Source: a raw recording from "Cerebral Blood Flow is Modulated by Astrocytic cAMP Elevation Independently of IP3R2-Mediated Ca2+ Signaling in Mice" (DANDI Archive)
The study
The authors ask whether a rise in astrocyte cAMP changes blood vessel diameter in mouse cortex, and whether calcium release through IP3R2 is needed. bPAC, a bacterial enzyme that makes cAMP under blue light, is expressed in astrocytes by AAV. Control mice and IP3R2 knockouts are among the comparisons.

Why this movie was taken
One of many recordings in the collection, not chosen for what it shows. A male C57BL/6 bPAC mouse, 10 weeks old, under ketamine-xylazine; somatosensory cortex from above, one-photon macroscope. Left: fluorescence of a red astrocyte calcium indicator (brighter when calcium rises); vessels are dark, single cells are not resolved. Right: smoothed brightness change from the first 14 s (mid-grey none, white brighter, black dimmer; range ±58.2%, set for this movie). Blood volume, movement and bleaching also alter brightness; motion and bleaching are uncorrected. A 25 ms blue pulse is expected at about 14 s, a time taken from the study's other recordings and not stored in this file. Excerpt of 0-89.4 s, 150 frames, 0.6 s apart, each averaging 3 raw frames. Scale not recorded.

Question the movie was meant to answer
Does the astrocyte calcium signal change after a blue-light pulse in a bPAC mouse, and if so when, where and in which direction?

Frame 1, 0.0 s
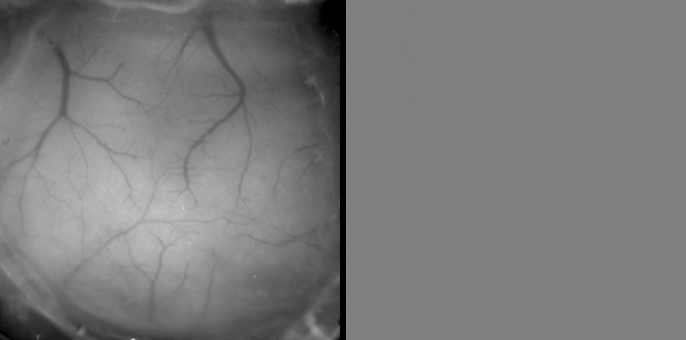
Astrocytes tile this cortex and wrap its vessels with endfeet, so a change in their chemistry can reach both neurons and blood flow. Their calcium normally rises when Gq-coupled receptors generate IP3 and IP3R2 channels release calcium from the endoplasmic reticulum. cAMP is a separate messenger, made by adenylyl cyclases downstream of Gs-coupled receptors such as β-adrenergic receptors. Here bPAC lets a light pulse make cAMP from ATP inside astrocytes without a transmitter, testing whether cAMP alone can engage calcium signalling. This mouse is not described here as a knockout, so IP3R2 is presumably present.

The astrocytes are at their resting calcium level, before the expected pulse: the change map is uniformly flat, with no region above or below baseline. The indicator glows across the window, strongest in the central and lower cortex, which may reflect expression or illumination rather than higher calcium. Branching pial vessels stand out dark because blood carries no indicator and haemoglobin absorbs light, so dilation could itself dim the signal. Ketamine-xylazine probably keeps astrocytes quiet, since xylazine suppresses noradrenaline release and anaesthesia reduces astrocyte calcium activity in other studies. One frame cannot show whether spontaneous events occur.

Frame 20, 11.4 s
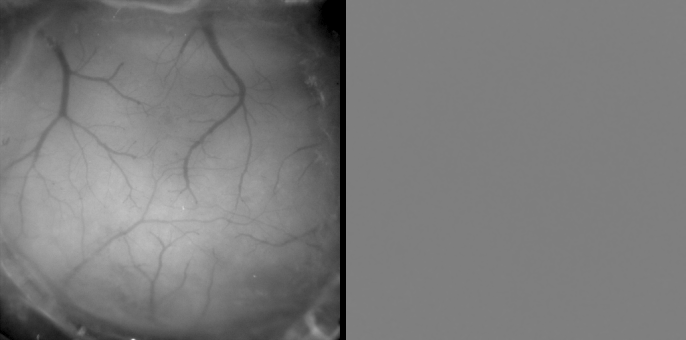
The astrocyte population stays at rest through these 11 s: the indicator neither rises nor falls anywhere in the window, and the pial vessels keep the same course and apparent width. No wave or patch of calcium crosses the cortex, which fits the quiet state expected under ketamine-xylazine. Small or single-cell events could still be occurring, because this view pools many cells and the wide display range would hide changes of a few percent.

The steadiness also shows that bleaching, movement and blood volume are adding little so far, so a large shift after the expected pulse would stand out from this baseline. The light exciting the red indicator is not producing a visible calcium change through bPAC, as expected for an enzyme that absorbs blue light. Any slow cAMP production in the dark would be constant and, being part of the baseline, invisible here.

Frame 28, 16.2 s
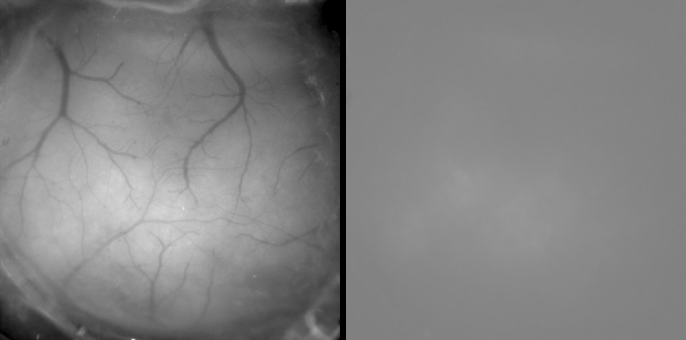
The astrocytes now begin to raise their calcium, about one to two seconds after the expected pulse. The indicator is still at baseline at 14.4 s, lifts very faintly by 15.6 s and is clearly up by 16.2 s, so the rise is accelerating. It is strongest as diffuse patches in the central and lower cortex, roughly ten percent above rest, with weaker brightening around them. Several patches rising together suggest many astrocytes responding in parallel, not a wave from one point; uneven light or bPAC expression could set where it is strongest.

The delay fits cAMP building up before calcium is engaged, perhaps through PKA sensitising IP3 receptors or Epac activating phospholipase C, but the movie cannot tell these apart. A direct blue-light effect on the indicator should be immediate, so a growing signal argues against it. Reduced blood volume could also brighten tissue, yet the pial vessels show no obvious narrowing.

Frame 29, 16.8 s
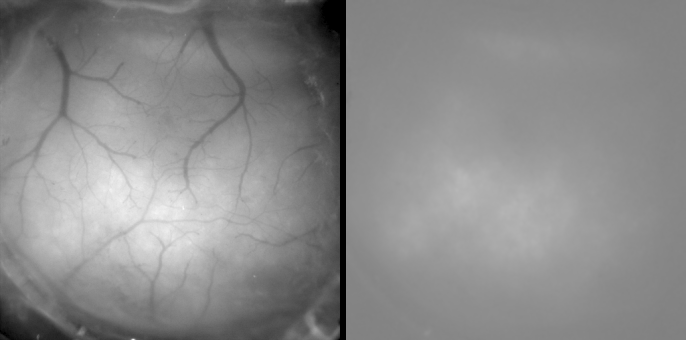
The astrocytes are releasing calcium much faster now: in 0.6 s the rise in the central and lower cortex has roughly doubled, from about ten to just over twenty percent above rest. The same patches that led at 16.2 s brighten in place while the tissue between them fills in. A fainter band near the upper edge and much of the remaining cortex also rise. No front sweeps outward, which strengthens the view that many astrocytes are responding in parallel, each to its own cAMP, with patches differing in strength or delay.

This steepening is what regenerative release would produce: calcium leaving the endoplasmic reticulum sensitises neighbouring IP3 receptors, so release feeds itself. IP3R2 is the probable channel, but nothing here tests it. The pial vessels keep their apparent width, so a fall in blood volume is an unlikely main cause of so large a gain, although capillary changes would not be seen.

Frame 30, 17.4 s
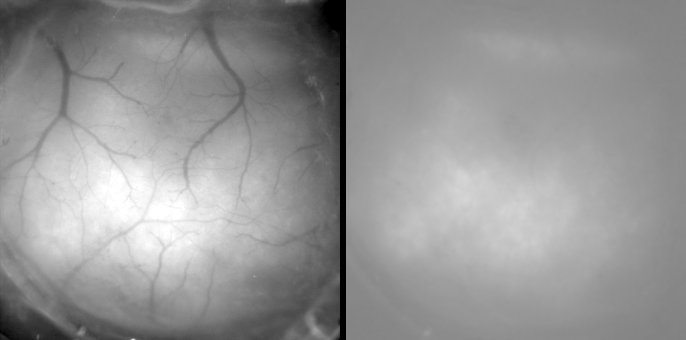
The astrocytes are still releasing calcium faster than they can clear it. The strongest patches go from a little over twenty to roughly 35-40 percent above rest in 0.6 s, a step at least as large as the last one, so there is no plateau yet. Release from the endoplasmic reticulum therefore probably still outruns SERCA reuptake and export across the plasma membrane, although indicator binding may delay the reported peak.

The leading patches have kept their positions while cortex between and around them brightens, joining them into one broad territory. The band near the upper edge rises too, while the cortex between it and the central territory lags. This favours regional differences in bPAC, indicator or light dose over a travelling wave. Scattered fluorescence also blurs the borders, so some fill-in may not be newly recruited cells. The pial vessels show no clear diameter change, so any vascular response is not yet visible at this scale.

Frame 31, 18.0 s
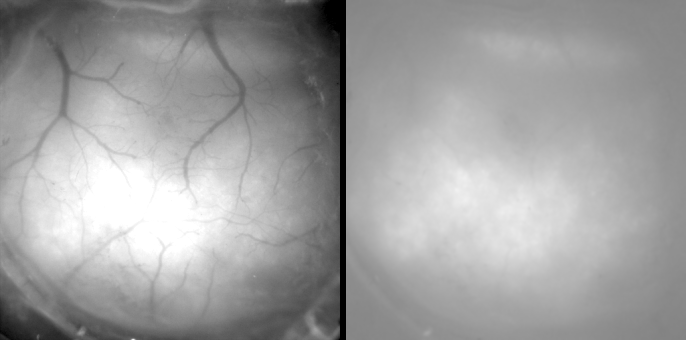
The astrocytes are still loading calcium, with no peak yet: the strongest patches climb from roughly 35-37 to 46-51 percent above rest in 0.6 s. This step, about 11 points, is slightly smaller than the 13 points of the last one, so the early acceleration has ended and the core has just begun to slow. Release probably still exceeds SERCA reuptake and export, but by a narrowing margin, perhaps because most responsive cells are now engaged or the stores are starting to empty. Indicator kinetics could also set this slope.

The leading patches and the upper band gain in place, and the lagging cortex between them rises too, though less. The response is therefore widespread and graded, and no front crosses the window. Fine vessels fade from view in the brightest cortex because the display saturates there, which should not be read as constriction. Large pial vessels outside it keep their apparent width, so calcium is rising before any visible change in their diameter.

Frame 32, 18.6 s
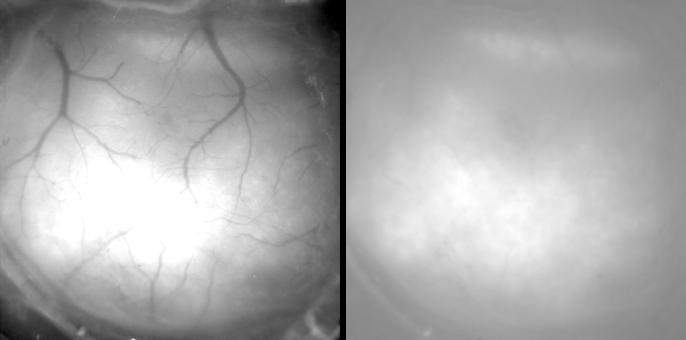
The astrocytes are still gaining calcium some 4 to 5 s after the expected pulse, but more slowly. The strongest patches rise from about 46-51 to 54-58 percent above rest, just touching the top of the map's range. That is a gain of about 8 points, after 11 and 13 in the two steps before. The moderately responding cortex around them slows less, climbing by about 7 points, and no decline has begun anywhere. Release, or calcium entry, therefore still exceeds clearance but by a shrinking margin, first where the response is strongest. A 25 ms pulse could sustain this because cAMP outlasts the light until phosphodiesterases degrade it: in neurons, a bPAC response to a brief flash peaked near 1 s and halved about 10 s after that (PMC8522238).

The same patches lead, and the upper band and the lagging cortex between rise more modestly. That stable ranking, without a moving front, further supports parallel activation of differing strength. Faint darker lines along some vessels in the map probably mark where less indicator lies. The large pial vessels show no clear width change.

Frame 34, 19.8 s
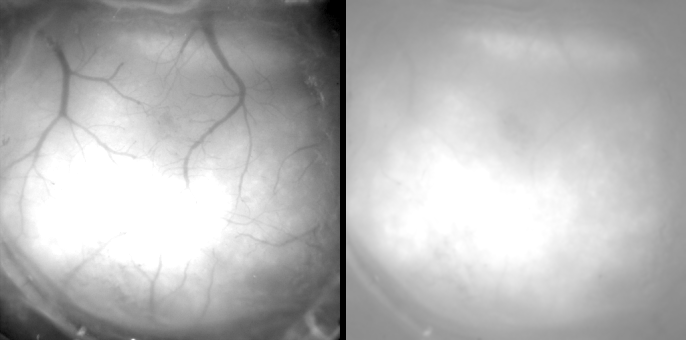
The astrocytes keep gaining calcium 5 to 6 s after the expected pulse. The responding core now exceeds the map's upper limit, near 58 percent, over a wide area, so its peak and any slowing there are hidden. The clipped area grows at both 19.2 and 19.8 s, but this is mostly cortex already rising in place as it crosses that limit, not a wave invading resting tissue.

Outside the core, every territory still climbs but clearly more slowly: the upper band, the lagging cortex below it and the flanks gain only about 3 to 4 points in this step, after roughly 5 to 7 in the one before. The band and the flanks gain a similar share of their rise so far, so the strong and weak regions are approaching their peaks nearly together. That shared timing suggests regions differ mainly in how large a response they make, perhaps through cAMP dose or indicator level. Release or entry still outpaces SERCA and export, but only just.

The large pial vessels show faintly as darker lines in the map, as expected where indicator-free blood lies over brightening tissue. Their widths do not clearly change, so this is not evidence of dilation.

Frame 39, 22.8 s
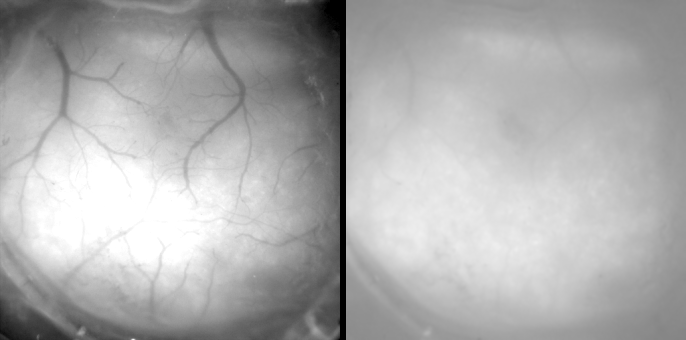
The astrocyte calcium response has passed its peak and turned to decline, about 6 to 7 s after the expected pulse. Flanks, upper band and weakly responding cortex mostly stop rising at 20.4 to 21.0 s, so the response crests almost together across the window. The core still exceeds the map's limit at 20.4 s, shrinks back by 21.0 s and is almost wholly within range by 21.6 s, falling to roughly 45 percent above rest by 22.8 s. SERCA uptake and export across the membrane therefore probably now outpace release, as stores deplete or high calcium inhibits IP3 receptors; cAMP may still be raised, since calcium can fall before its trigger does.

The flanks also fade, but less steeply. The lower left flank, at about 47 percent, now matches or slightly exceeds the core, so the most active territory no longer stands out. The fall occurs broadly in place, without a retreating front.

Fine vessels reappear because the bright core no longer saturates the display, not because they dilated. Large pial vessels show no clear widening, though greater capillary blood volume could contribute to the dimming.

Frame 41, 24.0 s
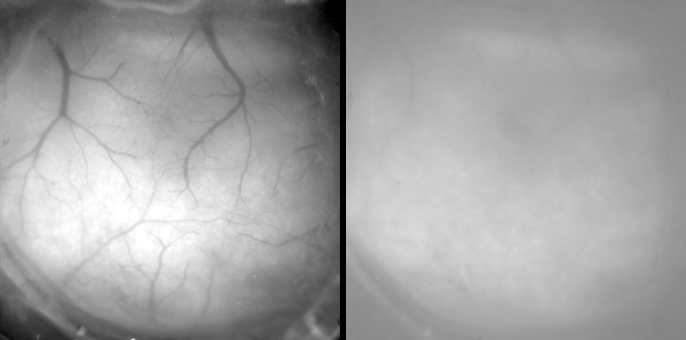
The astrocytes keep clearing calcium at a steady rate: the responding core falls from roughly 45 to 34 percent above rest in 1.2 s, by about 5.5 points at each step. The core rose by up to about 13 points per 0.6 s, so it falls at less than half the speed of its steepest rise. That asymmetry fits rapid release followed by slower SERCA uptake and membrane export, perhaps with some release continuing while cAMP lasts. Slow calcium unbinding from the indicator could also stretch the fall.

The core, flanks and upper band all fade in place. The lower left flank loses only about 4 points per step and is now the highest territory, near 39 percent, while weak cortex such as the small upper central patch loses about 3 because it had gained least. Absolute differences between regions therefore shrink without a retreating front, as expected if astrocytes recover locally and in parallel. All of the responding cortex remains above baseline. The large pial vessels show no clear widening, so dilation is not an evident cause, although capillary blood volume remains untested.

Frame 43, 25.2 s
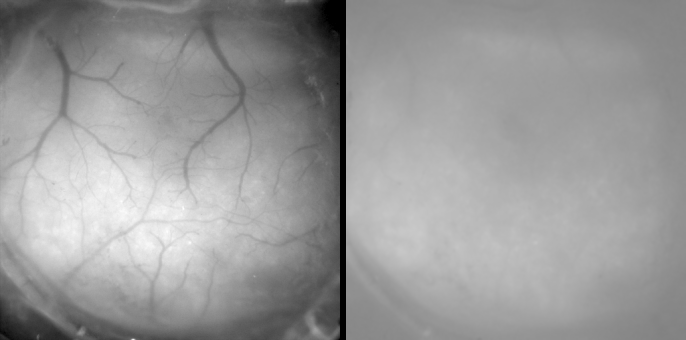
The astrocytes continue to clear calcium, with no sign of a second release: the core drops from roughly 34 to 25 percent above rest in 1.2 s, through an intermediate level near 29-30 percent at 24.6 s. That is a loss of about 9 points, against 11 in the previous interval, so recovery in the core has begun to slow slightly as calcium falls. A first-order decay would slow in this way, though more strongly if the core were simply returning to its starting level. SERCA uptake and membrane export probably still outpace any release that lingering cAMP supports.

The weak upper central patch also falls, to a little over ten percent, while the lower cortex, especially its left flank at about 31 percent, stays highest. Fine mottling and a few tiny bright points persist there as the diffuse signal fades, perhaps small groups of astrocytes or processes recovering later, though uneven indicator is equally possible. The large pial vessels keep their apparent width; their traces in the map weaken because the surrounding tissue is returning toward baseline.

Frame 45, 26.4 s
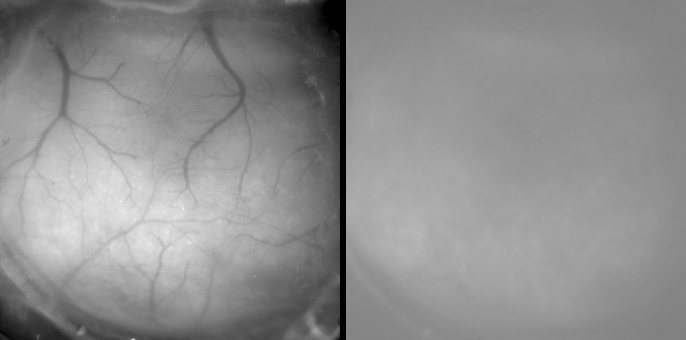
The astrocytes are still returning toward resting calcium, with no second release. The formerly strongest cortex falls from roughly 25-26 to 15-17 percent above rest in 1.2 s, through an intermediate level at 25.8 s. That loss, about 9 points, equals the last one even though less calcium remains to clear, so the fall is closer to a straight line than to a simple exponential return to the starting level. Pumps already working near their limit, or a true end point below the starting level, could both give that shape.

The weak upper central cortex and the upper band are now less than about ten percent above baseline, while the lower left flank keeps the most signal, about 23 percent. The core led the rise, but this flank now recovers last, so response size and recovery time are partly separate. Because the flank began to fall at about the same time as the rest of the cortex, slower clearance or longer-lasting cAMP there is more likely than a later peak. A few tiny bright points persist in place, neither spreading nor flashing, so they give no sign of renewed local release.

The large pial vessels keep their apparent width, leaving no visible vascular response to this calcium rise so far.

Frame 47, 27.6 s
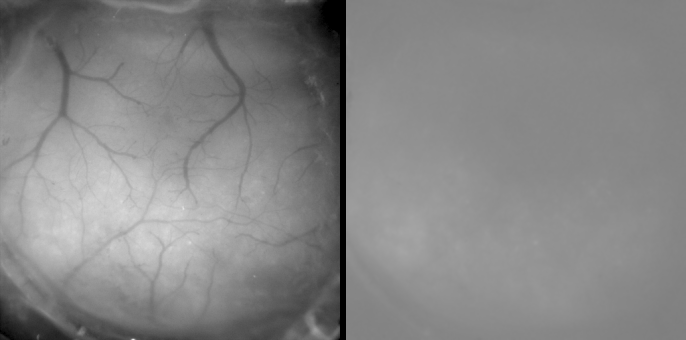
The astrocytes in the upper cortex have almost returned to resting calcium, while those of the lower left flank still hold a modest excess. That flank falls from roughly 23 to 15 percent above rest in 1.2 s, passing through about 19 percent at 27.0 s, whereas the former core is already down to 8-10 percent and the upper central cortex and upper band are within about four percent of baseline. The flank loses about 8 points, as much as in each of the last two intervals, and the core only slightly less than before, so calcium is still falling almost in a straight line. SERCA and membrane pumps therefore do not yet slow as a simple return to the starting level would predict, although slow indicator unbinding or a growing change in blood volume could also shape the fall.

The flank's residual signal shrinks in place, without spreading into recovered cortex, and the tiny bright points fade with it, which argues against renewed release. Whether cAMP is still raised cannot be read from calcium. The large pial vessels keep their apparent width. The next test is whether the signal settles at baseline or undershoots it, which could reflect lower calcium, greater blood volume or bleaching.

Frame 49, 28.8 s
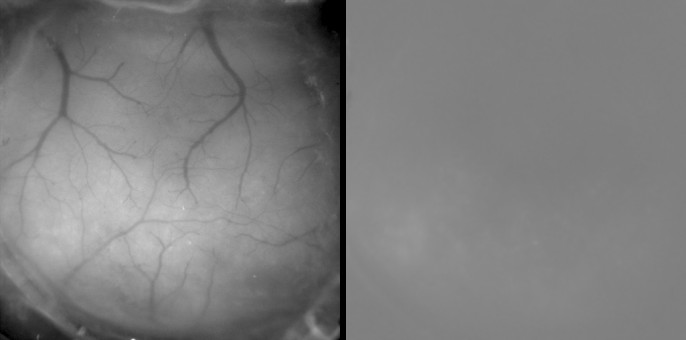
The astrocytes have now brought calcium back to about rest over most of the upper and right cortex, and only the lower left flank keeps a clear excess. That flank slips from roughly 15 to 9 percent above baseline in 1.2 s, through about 12 percent at 28.2 s, while the former core and the rest of the lower cortex keep only some 2-4 percent. The flank loses about 6 points, less than the 8 of the last interval, and the core slows too, which fits pumps working more slowly as calcium nears rest, although slow indicator unbinding remains possible.

The last strong signal is a compact, mottled patch that shrinks in place. Astrocytes there probably clear calcium more slowly or received longer-lasting cAMP, but a local difference in indicator could also contribute. The upper central cortex sits at baseline or perhaps a shade below it, too little to call an undershoot. Because calcium is nearly at rest about 15 s after the expected pulse, any cAMP that persists is not holding it visibly high. The large pial vessels keep their apparent width.

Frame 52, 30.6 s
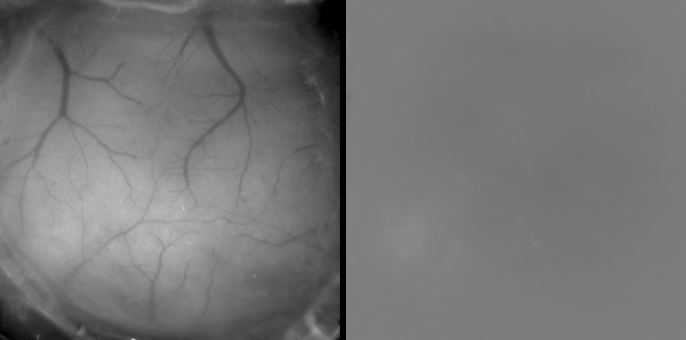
The astrocyte signal is now slipping below its resting level over much of the upper, central and right cortex, so it undershoots rather than settling at baseline. The shade suspected at 28.8 s deepens at each step and broadens, to perhaps 3-5 percent below rest by 30.6 s. Only the lower left flank stays above baseline, by a few percent, and it fades in place.

Pumps still running fast after the load, or stores left partly empty with less spontaneous release, could take calcium below rest. Greater blood volume is an equally plausible cause, because haemoglobin absorbs the light and small vessels could fill without the pial vessels showing it; those keep their apparent width. Bleaching alone fits less well, since the signal was nearly steady before the expected pulse and this loss appears within a few seconds. Whether the dip recovers or persists will help: recovery would argue against bleaching, but would not separate calcium from blood.

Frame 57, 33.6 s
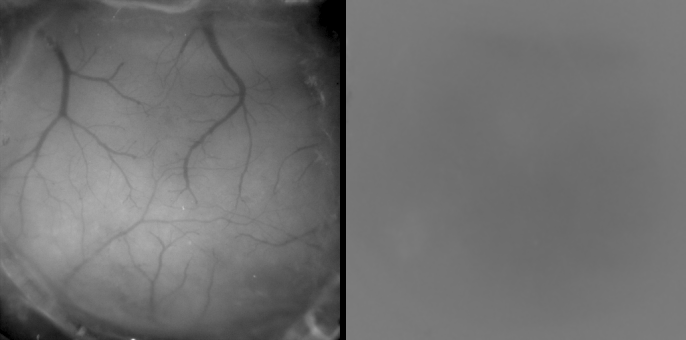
The astrocyte signal keeps sinking below rest and has not begun to recover. The central and right cortex goes from about 2-5 to 7-9 percent below its starting level and is still losing about a point between the last two frames, so the dip has not reached its floor there. The lower left flank, the last to hold excess calcium, crosses its resting level at about 32 s and is now roughly 3 percent below it, still less depressed than its surroundings.

The dip is not uniform: the upper band, which had responded, is also about 7 percent below rest, while the small upper central patch dips less than the cortex around it and the window margins lose only about 2 percent. This links the loss to the responding territory and makes uniform bleaching less likely as the main cause; two control mice given the same pulse lose less than one percent by this time. Probably either calcium falls below rest, through continued pumping or depleted stores, or astrocyte signals locally increase capillary blood volume. The large pial vessels keep their apparent width, which does not exclude the second.

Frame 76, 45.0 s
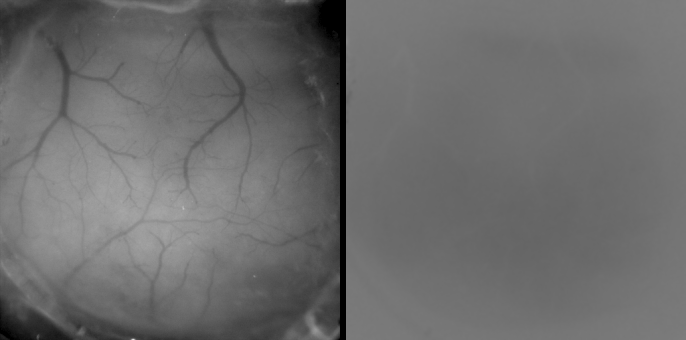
The astrocyte signal settles into a broad, sustained undershoot, with no recovery and no second calcium release about 31 s after the expected pulse. The lower left flank loses its last visible distinction from the neighbouring left cortex by roughly 39 s and then sinks on to about 10 percent below rest, so even the slowest territory joins the dip, only later. The former core reaches about 11 percent below its starting level and changes little after about 40 s, while the window margins lose only about 2 percent.

Such a plateau fits a new, lower balance between calcium leak and pumping, perhaps with stores depleted or lingering cAMP favouring reuptake. A sustained increase in capillary blood volume could look the same. Bleaching may add a little, but two control mice given the same pulse are only about one percent down by now.

Several pial vessels now show as faintly lighter lines in the change map, meaning they dim about one point less than nearby tissue. Indicator-free blood would do this, as would slight narrowing, so it offers no support for pial dilation; their widths stay within about one percent of the start.

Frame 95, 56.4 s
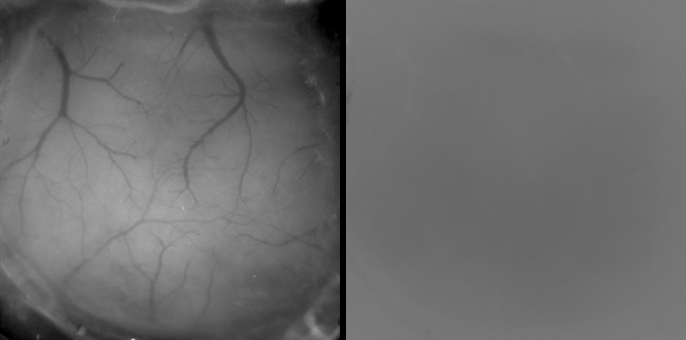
The astrocyte signal reaches the floor of its undershoot in this interval and then perhaps begins to lift, with no second calcium release. The former core touches about 11.5 percent below its starting level around 48-51 s and stands near 10.5-11 percent at 56 s. The pattern holds, with the window margins dipping least and the small upper central patch dipping less than the lower cortex around it.

A level this steady suggests a maintained state, because steady bleaching should have kept deepening the loss over these 11 s; a small contribution hidden by slow recovery remains possible, since control mice lose a few tenths of a percent in the same time. Calcium may be held below rest by a shifted balance of leak and pumping or by incompletely refilled stores, perhaps with lingering cAMP. Equally, a lasting rise in capillary blood volume could absorb more light while calcium sits near rest.

The large pial vessels stay on average within about half a percent of their starting width, and the faint lighter traces along some of them still mean only that they dim less than the tissue.

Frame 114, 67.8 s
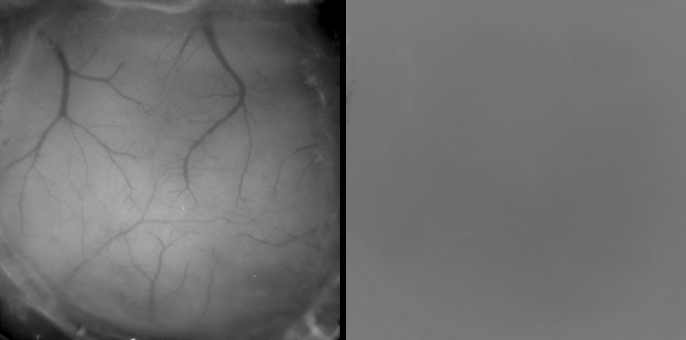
The astrocyte signal stays below rest but makes a small partial recovery, with no second calcium release. The undershoot eases by about two points, mostly between 59 and 66 s and over most of the cortex: the former core goes from nearly 11 to about 8.5-9 percent below rest, the lower left flank from about 10 to 8 and the upper band from about 7 to 5.5. The far right lifts least. Because even the flank that cleared calcium last joins in, late clearance does not delay this recovery.

The lift weakens bleaching as the main cause, since lost indicator would not regain brightness. Stores may be slowly refilling and the leak-pump balance returning to normal, or a raised capillary blood volume may be subsiding. The vessels lend some support to the second: several large pial vessels narrow by about one to two percent while the tissue brightens. That is only about a tenth of the smallest distance this view resolves, and one shared drift does not prove a cause.

Pale traces along these vessels keep about the same strength. The field does not shift or lose focus, so movement is an unlikely source of either change.

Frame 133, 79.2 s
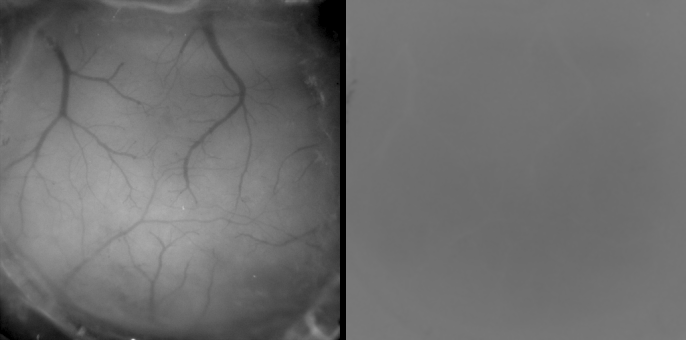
The astrocyte signal remains below rest about 65 s after the expected pulse, with no second calcium release, and the partial recovery seen up to 67.8 s has stopped. Between 67.8 and 79.2 s the former core holds at about 8.5-9 percent below its starting level, the lower left flank at about 8 and the left cortex at about 7, with changes of only a few tenths of a point. No region keeps lifting.

A stalled recovery suggests either that calcium handling has reached a second steady balance, with stores still partly depleted, or that capillary blood volume has stopped subsiding. Slight bleaching could also mask some further recovery, because control mice given the same pulse lose about two to three percent by this time, in a slow steady slope. The flank sits close to the former core and is not the most depressed territory, so clearing calcium late does not predict a deeper lasting undershoot.

The left pial trunk and its branch are now about two to three percent narrower than at the start, close to the limit of reading, and the right trunk changes by about one percent. The vessels' pale traces do not strengthen.

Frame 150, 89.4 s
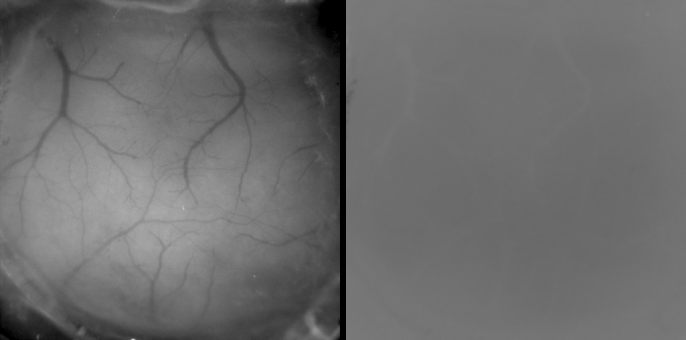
The astrocyte signal ends the excerpt still below rest, about 75 s after the expected pulse, with no second calcium release. After holding level it sinks slightly again from about 84 s, to 9-10 percent below its starting level in the central and right cortex and about 7-9 in the left, so the partial recovery of 59-66 s is not completed. The slow steady fading seen in control mice, about three percent by now, could account for some of this; a lasting shift in calcium handling and raised capillary blood volume remain possible for the rest.

Pale traces along the large pial vessels fluctuate from frame to frame with little lasting change. The left pial trunk and its branch end about two to three percent narrower than they began and the right trunk about one percent, with no shift of the field. A vessel in a control mouse keeps its width within half a percent, but a change this small needs higher magnification to be trusted.

Overall, the astrocytes answer with one widespread calcium rise that starts within about two seconds, peaks some 6 s after the pulse and clears by about 15 s. The timing fits bPAC-made cAMP engaging calcium release, and two control mice given the same pulse show no rise. Without an IP3R2-knockout comparison the route is not established.

